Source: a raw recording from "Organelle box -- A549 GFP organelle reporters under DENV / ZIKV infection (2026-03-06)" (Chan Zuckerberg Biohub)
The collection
Live A549 human lung adenocarcinoma cells, each well carrying one GFP-tagged organelle marker, were imaged in 3D every 6 h on a spinning-disk confocal: two uninfected wells, one with Dengue virus and one with Zika virus. With this marker there are 17 uninfected fields (wells A3, B3), 9 Dengue (C3) and 9 Zika (D3).

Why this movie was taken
It is one uninfected control field from well A3, for comparison with the infected wells; it was not chosen for what it shows. Left: GFP-tagged VPS35, a marker for retromer/endosomes, as a maximum projection that may not span the cells' whole depth (gamma 0.7, fixed contrast, reduced in size; brightest parts can saturate). Right: label-free phase of the same field, one plane, reconstructed from brightfield. Scale 0.353 µm per pixel. Only 4 frames, at 0, 6, 12 and 18 h after the first; cells can move, divide or detach unseen between them. No correction for bleaching, drift or focus was added. The archive's predicted nucleus and membrane channels are not shown. Fields of one well may overlap and are not independent replicates.

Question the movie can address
In uninfected cells, how do the VPS35 signal and the cells' number, shape and arrangement compare across the four time points, and does anything change?

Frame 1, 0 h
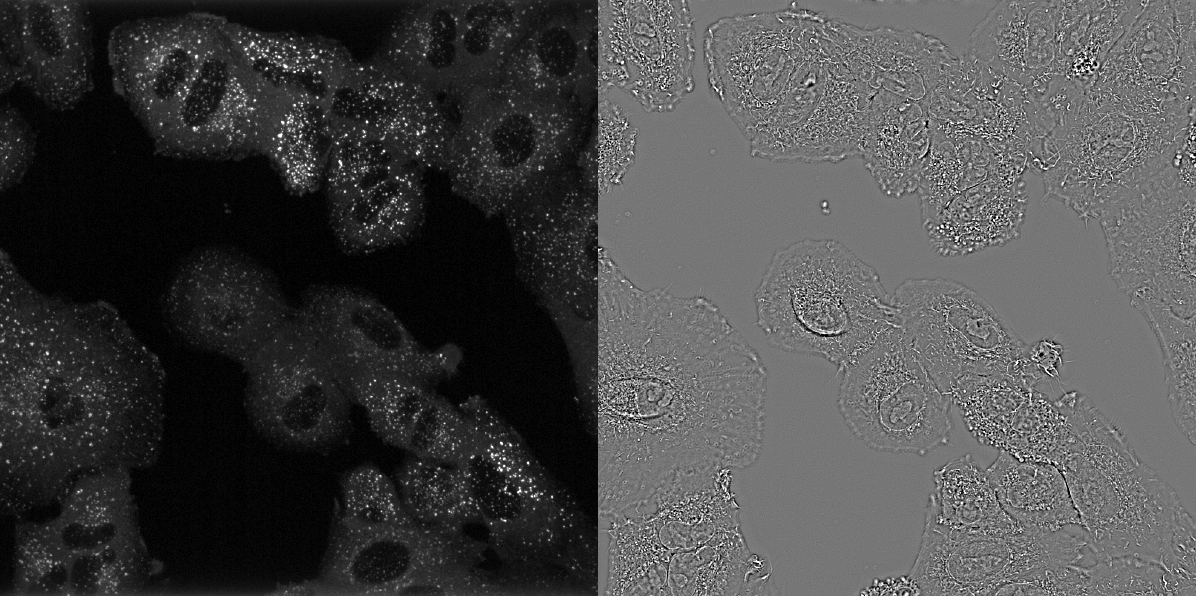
These A549 lung epithelial cells sort membrane cargo through retromer, whose core subunit VPS35 carries the GFP. In other work, VPS35 binds VPS26 and VPS29 in the cytosol, and Rab7 and sorting nexins recruit the trimer to endosomes. There it rescues receptors and transporters from lysosomal degradation, sending them to the Golgi or the cell surface. The marker therefore reports both membrane-bound retromer and a soluble pool. This uninfected field sets the baseline against which Dengue- or Zika-induced changes would be judged.

Both pools are evident now: VPS35 forms many discrete puncta, presumably endosomes, over a diffuse cytoplasmic haze that is largely excluded from the oval nuclei. Dots over nuclei probably lie above or below them, merged by projection. Neighbours differ strongly: some cells in the upper island hold dense, bright puncta, while the central group has fainter, finer ones. Expression level, endosomal load or cell thickness could each explain this, so heterogeneity exists without virus.

The cells are subconfluent, joined in islands with free edges facing bare substrate, which leaves room to spread, migrate or divide. Most are flat and well spread; one central cell bears a small rounded protrusion containing diffuse VPS35, possibly a bleb or a retracting edge.

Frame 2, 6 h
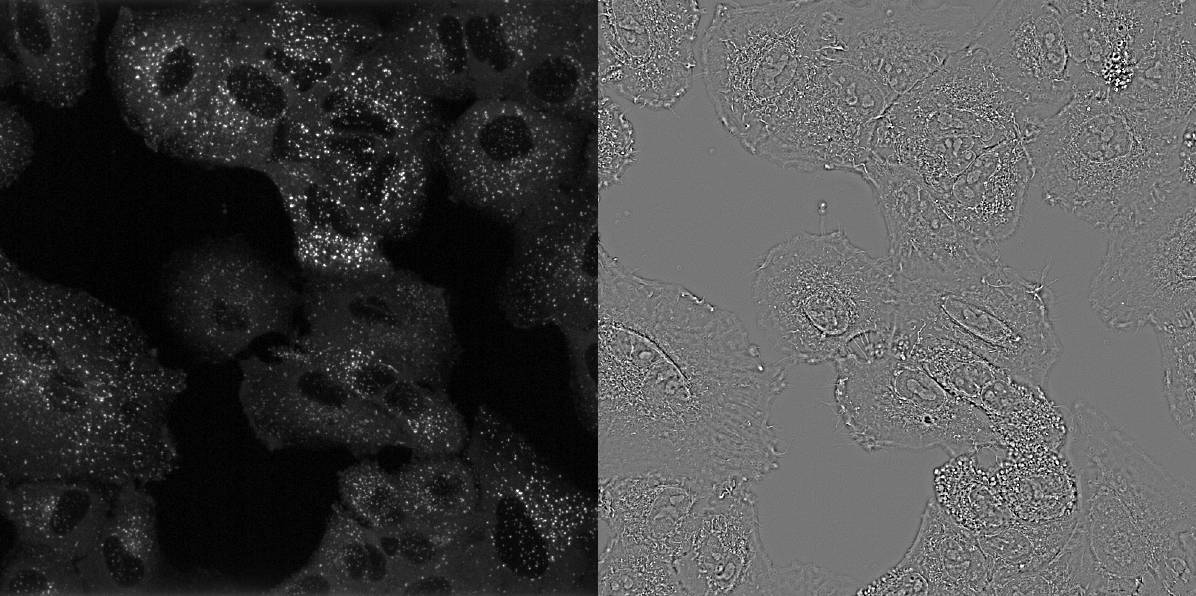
The cells used the free substrate to spread and migrate, and the islands have joined. A cell at the lower edge of the upper island now reaches the central group. The dim round cell of that group extends thin lamellae, plain in phase but almost without VPS35, to the upper island and to the large spread cell. These bridges divide one continuous bare area into three, and bare substrate falls from about 27% to 21% of the field. Actin-driven protrusion followed by adhesion would explain this, though neither was imaged.

The cell reaching down from the upper island carries densely packed VPS35 puncta between its nucleus and the new contact. It may be the small puncta-rich cell seen earlier, with endosomes gathered toward its front, but thicker cytoplasm or cell overlap would also concentrate projected signal.

The central cell that bore the rounded protrusion has lost it and flattened into a broad sheet, so the protrusion was transient and not a sign of death. In the upper island, two closely paired nuclei now lie well apart. Along the bottom, two nuclei lie where one large nucleus lay, so a division between frames is possible. The two cells just above them have become coarsely granular in phase without matching bright VPS35.

VPS35 itself keeps its puncta-plus-haze pattern, so position and shape vary without infection.

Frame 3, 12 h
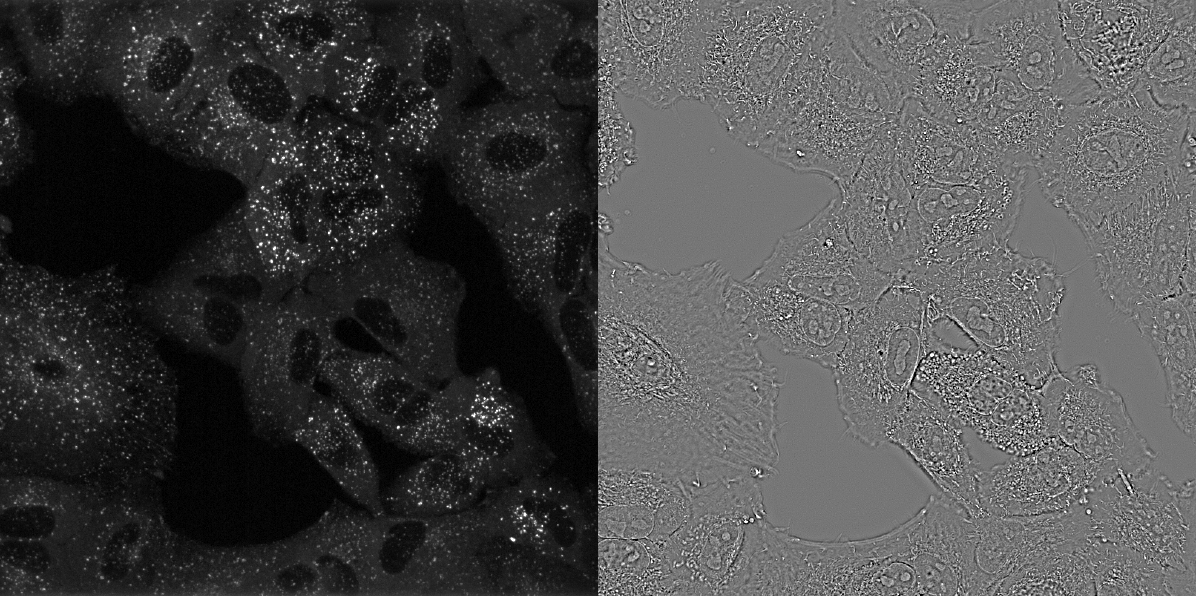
The epithelial cells kept closing the bare substrate, now about 15% of the field, as each of the three openings shrank. One cell in the upper-right group appears to be in mitosis. It lacks a normal nucleus, VPS35 haze fills its interior, and only an irregular bar about 14 µm long excludes the marker, as a chromosome plate would once the nuclear envelope has broken down. Proliferation therefore probably helps to fill the sheet.

Other changes fit divisions between frames. The dim round cell bordering the large spread cell has been replaced by two adjacent cells, each with its own nucleus and similarly weak VPS35, although a neighbour moving in is possible. At the lower right, two cells with bright puncta beside their nuclei lie near where one large-nucleus cell with a similar cluster lay, so this clustering is not new.

Along the bottom, cells meet the remaining gap with a smooth concave edge, a shape suggesting tension, perhaps from contractile actin. Small cell-free gaps have opened within the central group, so cells also pull apart.

The puncta once packed at the upper contact are now spread around that cell's elongated nucleus. The strongly granular central cell still has two nuclei and only moderate VPS35, so its granules are probably not mainly retromer endosomes.

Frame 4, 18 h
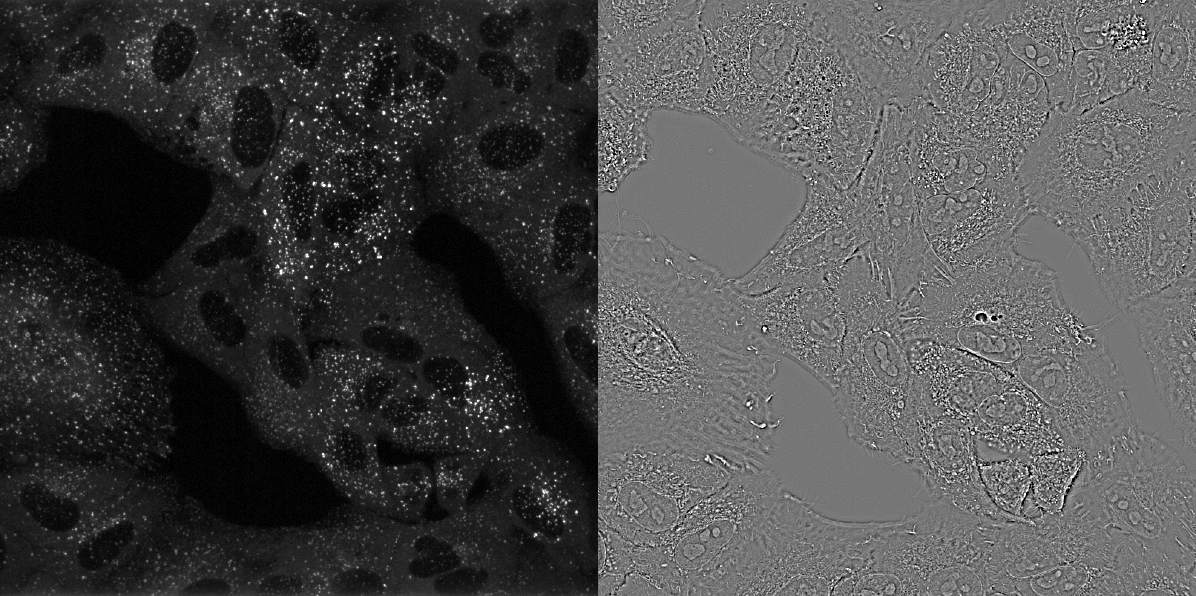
The epithelial sheet kept closing its open spaces, leaving about 10% of the field bare. The upper island and right-hand cells, already in contact, have extended their junction, so the tip of the cleft between them has retreated by about 15 µm. The gaps above and below the large spread cell have also shrunk. Spreading, crawling and division could all contribute.

In the upper-right group, two nuclei separated by a cell border now lie where the cell with the bar-like exclusion was, supporting the reading that it was dividing. Refractile granules still lie beside one of them. In the lower central group, two small, closely paired cells occupy about the place of one, possibly sisters. The granular central cell still holds two nuclei, as in every frame, so these are not a new division; a binucleate cell or two tightly joined cells would fit.

Contacts remain dynamic: the dim cell beside the granular one has nearly closed a small gap as its nucleus turned, yet openings persist around the small pair, with taut-looking edges. That dim cell now contains two small refractile bodies that exclude VPS35, perhaps vacuoles or lipid droplets.

The puncta cluster beside the lower-right nucleus persists, while its neighbour's has loosened somewhat. Over 18 h, retromer kept its puncta-plus-haze pattern and cell-to-cell differences; arrangement changed far more than VPS35 distribution.

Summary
Retromer rescues membrane proteins from lysosomal degradation. In other work, Rab7 and sorting nexins recruit VPS35 complexes from the cytosol to endosomes (PMC6031384). Here GFP-VPS35 formed puncta over a diffuse haze in every frame, fitting bound and soluble pools, with lasting differences between neighbours.

The A549 cells changed mainly in arrangement. At 0 h, islands faced broad bare substrate. By 6 h, the upper and central islands had joined, with puncta packed at the new contact, thin lamellae reached the large spread cell, and one continuous open area had become three; a central cell had lost its rounded protrusion. At 12 h, those puncta had dispersed, two dim cells occupied one round cell's former place, and one upper-right cell appeared to be in mitosis, with two nuclei in its place at 18 h. The bare areas shrank throughout, while small openings persisted in the central group. Spreading, migration and probably division closed space while contacts were remodelled. The packing at the contact was temporary, but clusters beside the lower-right nuclei persisted.

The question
Partly. Cell arrangement answers clearly: bare substrate falls from about 27% to 21%, 15% and 10% of the field in phase, and 6 h shows the main new contacts. Two other uninfected fields, one from this well and one from the other, also closed steadily. Shapes vary, with spreading, elongation and taut-looking edges. Cell number is less certain: one probable mitosis at 12 h and several new nuclear pairs suggest proliferation, but an automatic nuclear count was unreliable and cells can cross the borders. Within cells, VPS35 shows no clear trend: the haze and the brightness of the brightest puncta stay nearly level, and puncta per cell area vary by about a tenth. Endosome traffic within 6 h gaps cannot be judged, and a few fields cannot establish differences between wells.

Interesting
First, the dim round cell at 6 h is followed by two similarly dim cells at 12 h. If they are sisters, VPS35 level may be inherited through division, but neighbouring central cells are equally dim, so one of them could also have moved in. Confidence is low; nuclear tracking every 10 minutes, with GFP measured per lineage, would test it.

Second, some cells are strongly granular in phase without matching bright VPS35. One central cell is so in all four frames, always with two nuclei, and two lower cells become so at 6 h. The granules could be lipid droplets, lysosomes or lamellar bodies, since A549 cells have alveolar type II features. That they are mainly not retromer endosomes is moderately likely; their identity is unknown. Lipid dye, LAMP1 and ABCA3 staining would distinguish them.

Third, the probable mitotic cell at 12 h has few bright VPS35 puncta and an almost even haze. Retromer may leave endosomes in mitosis, or cell rounding and focus may blur or hide the puncta. Confidence is moderate that the cell was dividing and low for the retromer reading. Imaging every few minutes with a DNA dye and full z-stacks would separate these.

